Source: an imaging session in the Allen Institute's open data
# Deep in visual cortex, activity peaks twice after a rewarded change of picture

A neuron that is shown the same picture again and again usually answers less each time. That fading is a useful memory, because anything different then stands out. The deep excitatory neurons of this mouse's primary visual cortex did something less tidy. They answered a change of picture, dropped back at the very next flash, and then rose again. Three to four seconds after the change, when the decision was over and the reward mostly drunk, as many of them were active as at the change itself. That second peak may belong to the reward as much as to the picture. The change showed more sharply in the summed glow of the surrounding tissue than in the number of active cells.

All measurements below come from one session in one mouse. The mechanisms are inferences, since nothing was manipulated and no inhibitory cells were recorded.

## The circuit and the task

Primary visual cortex receives the eye's signals through the thalamus, chiefly in layer 4. Layer 5, just beneath, sends results to other cortical areas and to the midbrain. The 193 excitatory cells described here, a few of which may be dendrites, lay 375 micrometres deep, probably near the border of these layers. They carried the calcium indicator GCaMP6f and were imaged 31 times a second.

Two signals matter. A *transient* is a sudden brightening of one cell, by about 13% or more. It probably marks a burst, because this kind of imaging misses most single spikes (Huang et al., 2021). The *neuropil* is the mesh of axons and dendrites between the cells, and its glow pools the activity of many excitatory neurons, near and far. That glow is subtracted from the cell signals given here. So is a steady twice-a-second flicker, apparently from the instrument.

The mouse, a 108-day-old male, had seen the same eight natural pictures in ten earlier sessions. One picture was flashed for 250 milliseconds every 750, with grey in between, until another replaced it. A lick at the change earned water. Occasionally a flash was left out. Five minutes of grey screen came before and after the hour of work, and ten showings of a 30-second film ended the session.

The mouse was keen but impulsive. It caught 131 of 155 changes, typically licking after 0.40 seconds. It also licked at about one in five unchanged flashes, which postponed the next change and produced long runs of one picture. A picture that had been repeating for at least nine seconds is called *well repeated* below, and serves as the baseline.

## 1. The cells peak at the change, and again seconds later

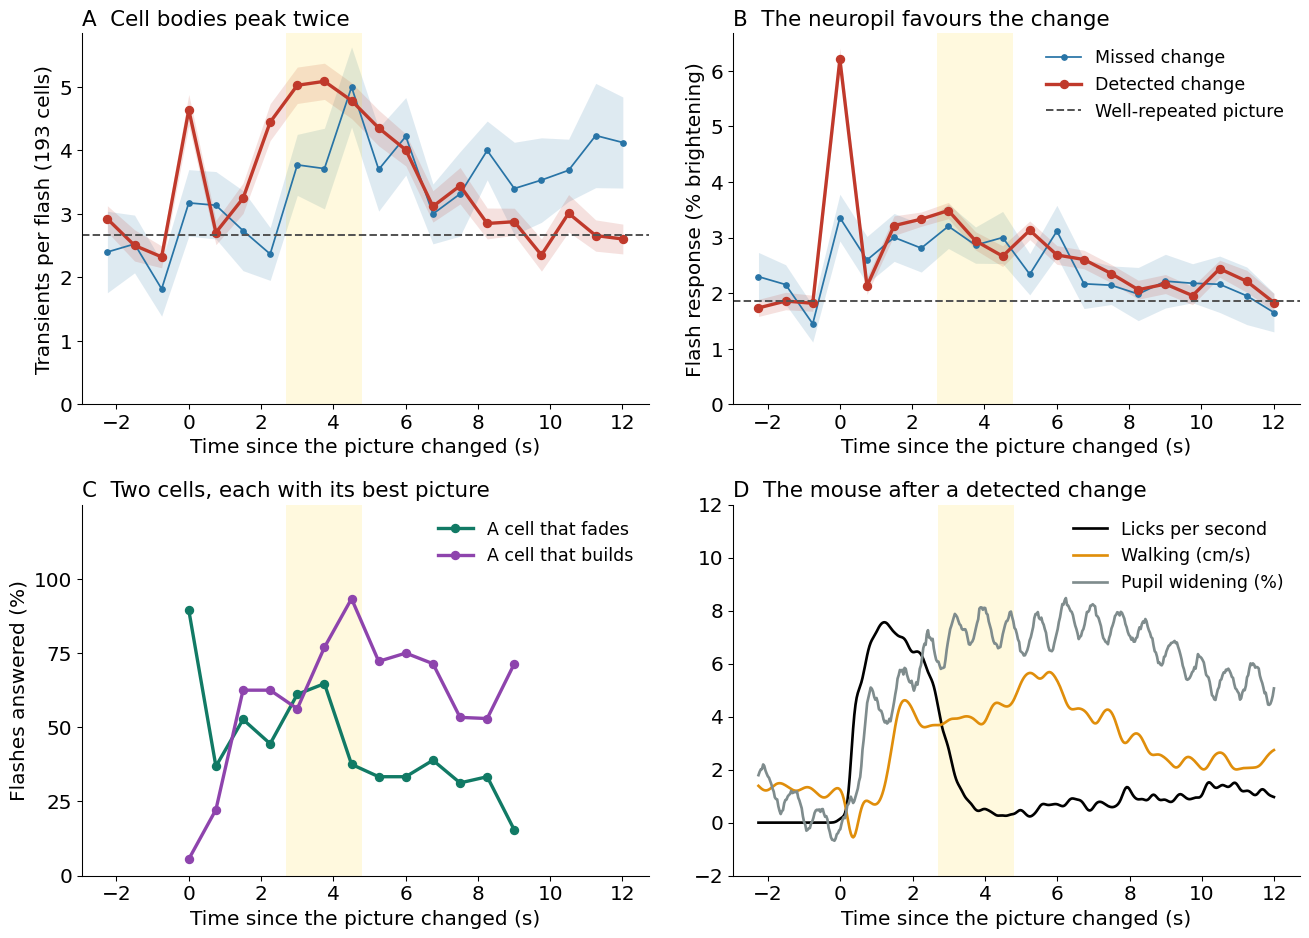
A well-repeated picture drew 2.7 transients per flash from the whole population. A changed picture drew 4.5, and its first repeat only 2.8. The flashes 3 to 4.5 seconds after the change (yellow band) then drew 4.9, and activity took until about eight seconds to settle. Picture for picture, the first peak was 1.7 times baseline and the second 1.8 times (95% interval 1.6 to 2.0).

The second peak appeared for all eight pictures and in each third of the hour. It exceeded the dip before it after 97 of 122 detected changes. It also remained selective. The 16 most dependable cells answered their favourite picture on 68% of flashes during it, against 39% at baseline, and answered other pictures on only 2%.

Cells differed in which peak they favoured. At one extreme, a cell answered 17 of 19 first appearances of its picture, and about half of flashes during the second peak. At the other, a cell answered just 1 of 18 first appearances, but 75% of flashes during the second peak. Most cells lay in between, and their leanings were only modestly repeatable (correlation 0.33 between halves of the trials).

Arousal may explain part of this. After a reward the mouse drank for nearly three seconds, began to walk, and widened its pupil by about 7%. Yet the second peak was still about 1.5 times baseline when the wheel was still. It was also 1.5 times (1.4 to 1.6) after allowing for walking, pupil, licking, gaze and brain movement together. Unrewarded licks at an unchanged picture produced no such peak, but these were typically single licks, against 17 in a drink.

Two things limit the finding. The dip coincided with the hardest licking and the largest brain displacement, and lasted longer when the mouse drank longer, so drinking may help to carve it, perhaps mechanically. And the ranking of the peaks depends on the measure. In average cell brightening, which includes activity too small to count as a transient, the change won: 1.9 times baseline against 1.4.

Other work offers two mechanisms. Reward activates VIP interneurons across the cortex, and these release excitatory cells from other inhibitory cells (Szadai et al., 2022). Separately, many upper-layer visual neurons grow more responsive over several seconds of stimulation while others fade, depending on which interneurons control them (Heintz et al., 2022). The 24 missed changes, which earned no water, cannot decide between these. They were followed by a smaller and statistically uncertain late rise, to 1.3 times baseline, and 19 of them were also followed by a belated lick. My guess is that a slow release from inhibition follows any new picture, and that reward and movement enlarge it.

## 2. The surrounding tissue marks the change more sharply than the cell count does

The neuropil (panel B above) behaved more as the textbook predicts. It brightened by 5.8% at a change and by 1.9% for a well-repeated picture, a threefold difference (2.7 to 3.2). This step at each flash lost nearly all its advantage by the first repeat, and was only 1.6 times baseline during the cells' second peak. But the glow between flashes swelled then too, so in overall level the neuropil also peaked again, about three-quarters as high. The surge at the change was under way within 100 milliseconds, before the brain began to shift with the lick at about 160 to 190 milliseconds.

Within the first quarter second, the neuropil's glow told a change from a repeat with a score of 0.87, where 0.5 is guessing and 1 is perfect. The number of transients in all 193 cells scored 0.68. A weighted sum of the cells did no better, although it reached 0.83 if somewhat less glow was subtracted from them. The cells signalled the change best through *which* of them brightened: comparing their pattern with that of the previous flash scored 0.95.

A change may therefore add a little activity to very many neurons, without recruiting a dedicated set of detectors here. Synapses that tire with use would do this, since a new picture arrives through rested ones. A model built on that idea reproduces much of how mice perform this task (Hu et al., 2021). The neuropil may be showing input from layers that adapt more strongly. It may also simply be the more sensitive instrument, since it pools far more neurons and has no detection threshold.

## 3. A few dependable cells can name the picture

Activity was very sparse. The median cell produced one transient a minute. The average flash drew about three from 193 cells, and 14% of flashes drew none. The median transient was a 27% brightening, but the 7% that more than doubled a cell's brightness supplied 27% of the summed amplitude.

Preferences were common and dependability was rare. In all, 139 cells (72%) distinguished the pictures better than chance, yet the typical one answered its favourite on just 6% of flashes. Only 16 cells answered more than a quarter of the time, and only four more than half. Those 16 were nearly single-picture cells: typically 89% of a cell's responses went to one of the eight.

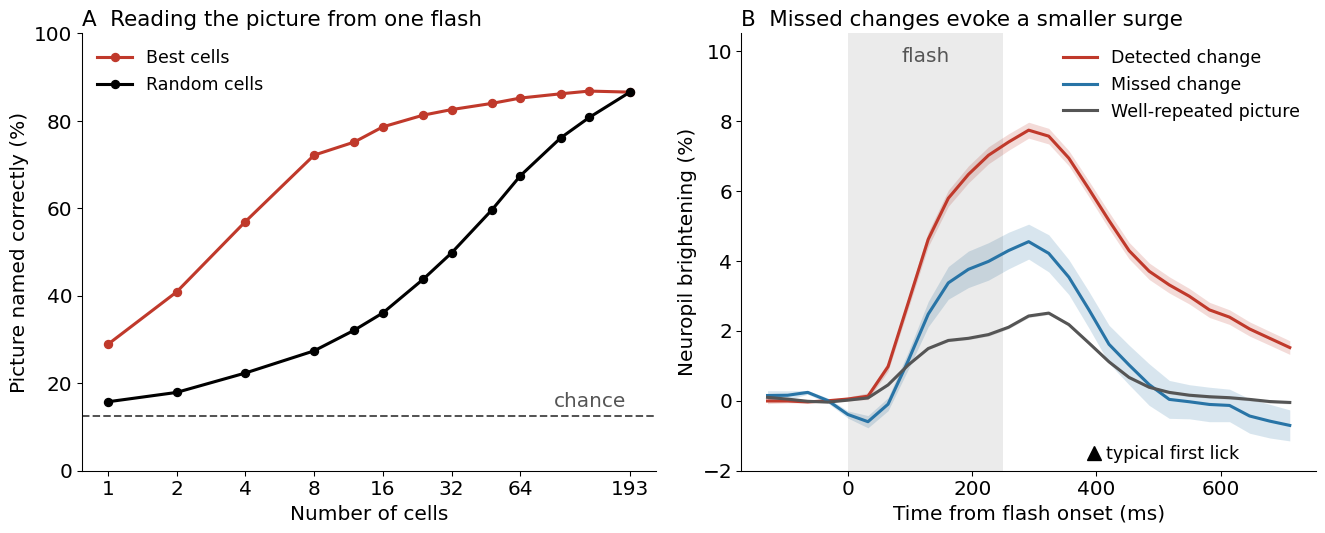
The cells' brightness identified the picture on 87% of single flashes set aside for testing, where chance is 12.5%. Transients alone gave 72%, and the local patches of neuropil alone 78%. The best eight cells reached 72% and the best sixteen 79%, whereas cells picked at random needed about 96 to reach 76%. The unreliable majority still counted, because the population scored 72% without its best sixteen. Information about the picture appeared about 65 milliseconds after flash onset.

Repetition weakened the message. Accuracy was 97% at a change, 95% during the second peak and 83% for a well-repeated picture.

This pattern is what a high threshold for bursting would produce, although missed single spikes exaggerate the sparseness. On this view, each picture pushes a few well-matched cells over the threshold on many flashes, and brings many others near it. A modest rise in excitability then recruits more of the right cells without scrambling the code.

## 4. Missed changes were represented, but more weakly

The cells' brightness identified the new picture on all 24 missed changes, and their transients alone on 16. The response was smaller, however (panel B above). The neuropil brightened by 3.5% on misses and 6.2% on hits, and the cells produced 3.4 transients against 4.7. Most of the neuropil difference remained after allowing for picture, pupil size and time in the session.

This suggests that the mouse licks when the total response is large enough. Two further observations broadly agree.

First, pictures with larger surges tended to be detected more often (rank correlation 0.76 across the eight). The rule was loose: the picture with the weakest surge was detected 16 times out of 18, and one with a middling surge only 11 times out of 19.

Second, the mouse licked at 45% of flashes that followed an omission, against 21% of comparable ordinary flashes. The cells produced at most a quarter more transients, and the neuropil's step was barely larger (2.5% against 2.2%). But its glow had already crept up during the pause. Measured from before the pause, it reached 3.5% against 1.9%, about as high as at other mistaken licks. The adaptation model of Hu and colleagues attributes such licks to synapses recovering during the pause. Here most of the extra glow built up before the picture returned.

Cause and effect are hard to separate. Mistaken licks followed larger neuropil responses, but the body was already stirring. The wheel was turning at 3.6 centimetres per second before those flashes appeared, against 1.7 otherwise. Allowing for movement and pupil before the flash lowered the neuropil's power to predict a mistaken lick only from 0.68 to 0.64. Including movement during the flash, which may be the start of the lick itself, cut it to 0.56, and the weighted pattern across cells then predicted nothing. This patch of cortex may supply evidence for the lick, echo the preparation for it, or both.

## 5. Different cells take the flash, its ending and the gap

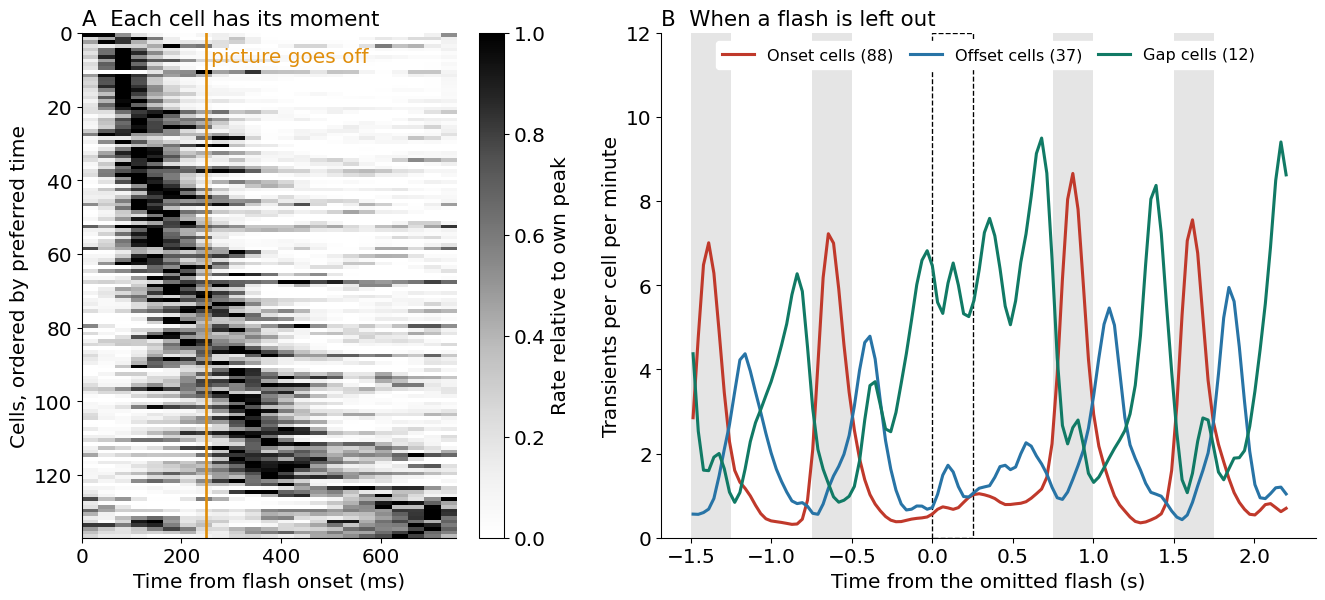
Of the 193 cells, 137 kept time with the flashes. Eighty-eight were most active while the picture was on. Another 37 peaked around 350 milliseconds, about 100 after it went off, and 32 of these also preferred particular pictures. They gave the population a second, weaker pulse of information about a picture that had already gone. With only one flash duration, a true response to the ending cannot be told from a very late response to the start. The remaining dozen or so were most active late in the grey gap. The groups shade into one another, but 94% of the cells fell in the same group in separate halves of the trials.

The gap cells look at first like predictors. Their rate rose from 1.4 transients a minute during a flash to about 5 just before the next. When the flash was omitted they carried on, at 6.8 a minute, until a picture returned.

They need not be expecting anything. On the plain grey screen after the task, with no rhythm to predict, they ran at a similar 5.8 a minute, although they had managed only 2.0 before the task. Across all cells, activity during omissions resembled activity on the grey screen (rank correlation 0.67, against 0.37 for activity during flashes). The simplest account is that pictures inhibit these cells and grey releases them.

No group gave a sharp burst when the missing flash was due. Activity during the omission identified the absent picture only 21% of the time, so little of it was held in ongoing bursts. Electrical recordings in this task likewise show firing that drifts on through an omission, with no distinct error response (Nitzan and Buzsáki, 2025). Upper-layer VIP interneurons are known to ramp up through omissions among familiar pictures (Garrett et al., 2020). Here a small excitatory minority had a similar time course.

## 6. The cells kept their pictures through an hour of repetition

More than 4,600 flashes brought no fall in the cells' activity. Transients per flash rose from 2.7 in the first twenty minutes to 4.1 in the last twenty, with most of the rise coming late. Of the 107 most active cells, 82 increased. The neuropil response shrank slightly (2.6% early, 2.3% late), and the mouse kept working to the end.

What the cells stood for stayed fixed. All 16 dependable cells kept their favourite picture. A readout learned in the first twenty minutes scored 84% in the last twenty, close to the 86% of one learned there.

The rise itself should not be taken for learning, and activity on the grey screen rose too. The tissue drifted and grew 12% brighter, and judging transients against current brightness shrank the 1.5-fold increase to 1.3. The pupil also widened by 11%. Allowing for that as well left between 1.0 and 1.3, depending on whether walking was considered. Growing arousal and easier detection could therefore explain the whole rise, and might hide some slow fatigue.

## 7. The film woke cells that the task barely used

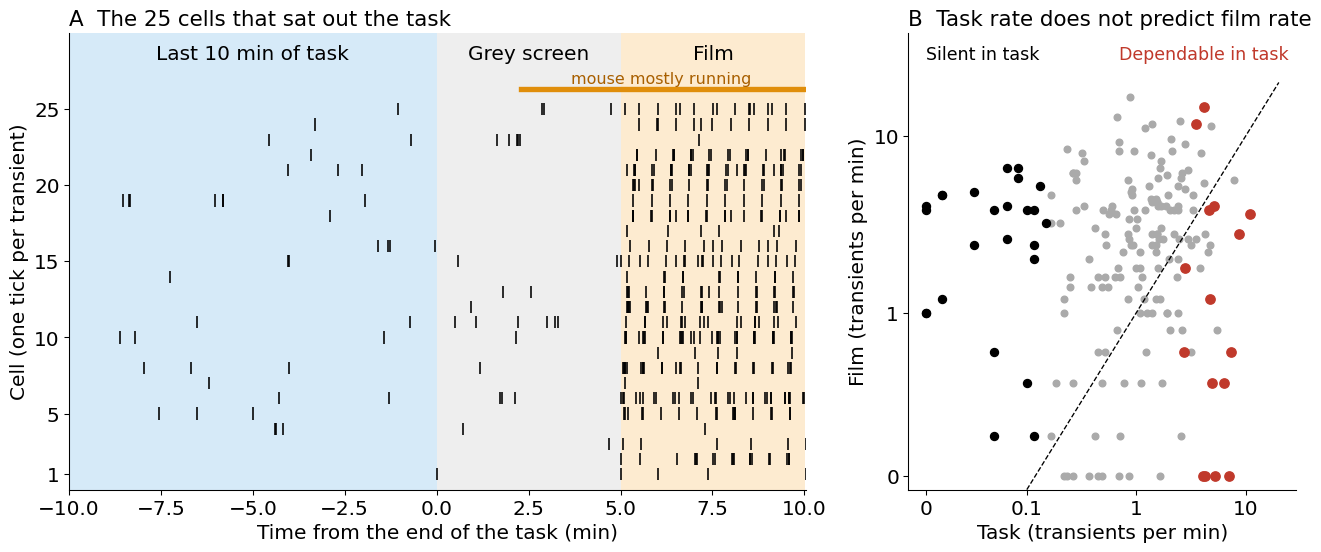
The film drove the population at 3.3 transients per cell per minute, twice the task average of 1.6. Transients that doubled a cell's brightness became five times as common. In all, 125 cells repeated their pattern well from one showing to the next (correlation above 0.3).

A cell's rate in the task said almost nothing about its rate in the film (rank correlation 0.06). This was not noise, since the ranking of cells was stable within the task (0.85) and within the film (0.90). Twenty-five cells had produced fewer than ten transients in the entire hour. During the film they averaged 3.1 a minute, about fifty times their task rate, and 20 of them responded reliably. Several of the task's most dependable cells fell silent.

The mouse ran hard during the film, at about 40 centimetres per second, as it never did in the task, so the higher rates cannot be credited to the film alone. But it had started running more than two minutes earlier, on the grey screen, and there the 25 cells produced only 0.14 transients a minute. Neither running alone nor a slow drift into focus woke them. Their share of the true population is unknown, because cells that were never active would mostly have gone unnoticed, a bias that also lowers the correlation between task and film.

The probable reason for the turnover is narrow tuning. Eight still pictures sample little of the visual world, and a film offers motion and hundreds of frames. Long familiarity may also have suppressed responses to the eight, as it does in the upper layers (Garrett et al., 2020), but this session had no new still pictures with which to test that.

## What this suggests about the circuit

These deep neurons seem to keep two things apart. Which cells burst depends on the picture, and that assignment held for an hour, through hits and misses alike. How many burst depends on recent history and on the state of the animal, and it nearly doubled in the seconds after a rewarded change. A downstream area could usually read the picture from a handful of these cells. It could find the moment of change by noticing that different cells had taken over, but not by counting their bursts, because the count was just as high four seconds later. Showing the same sequence with no water available would help to reveal whether that second peak belongs to the picture or to the reward.

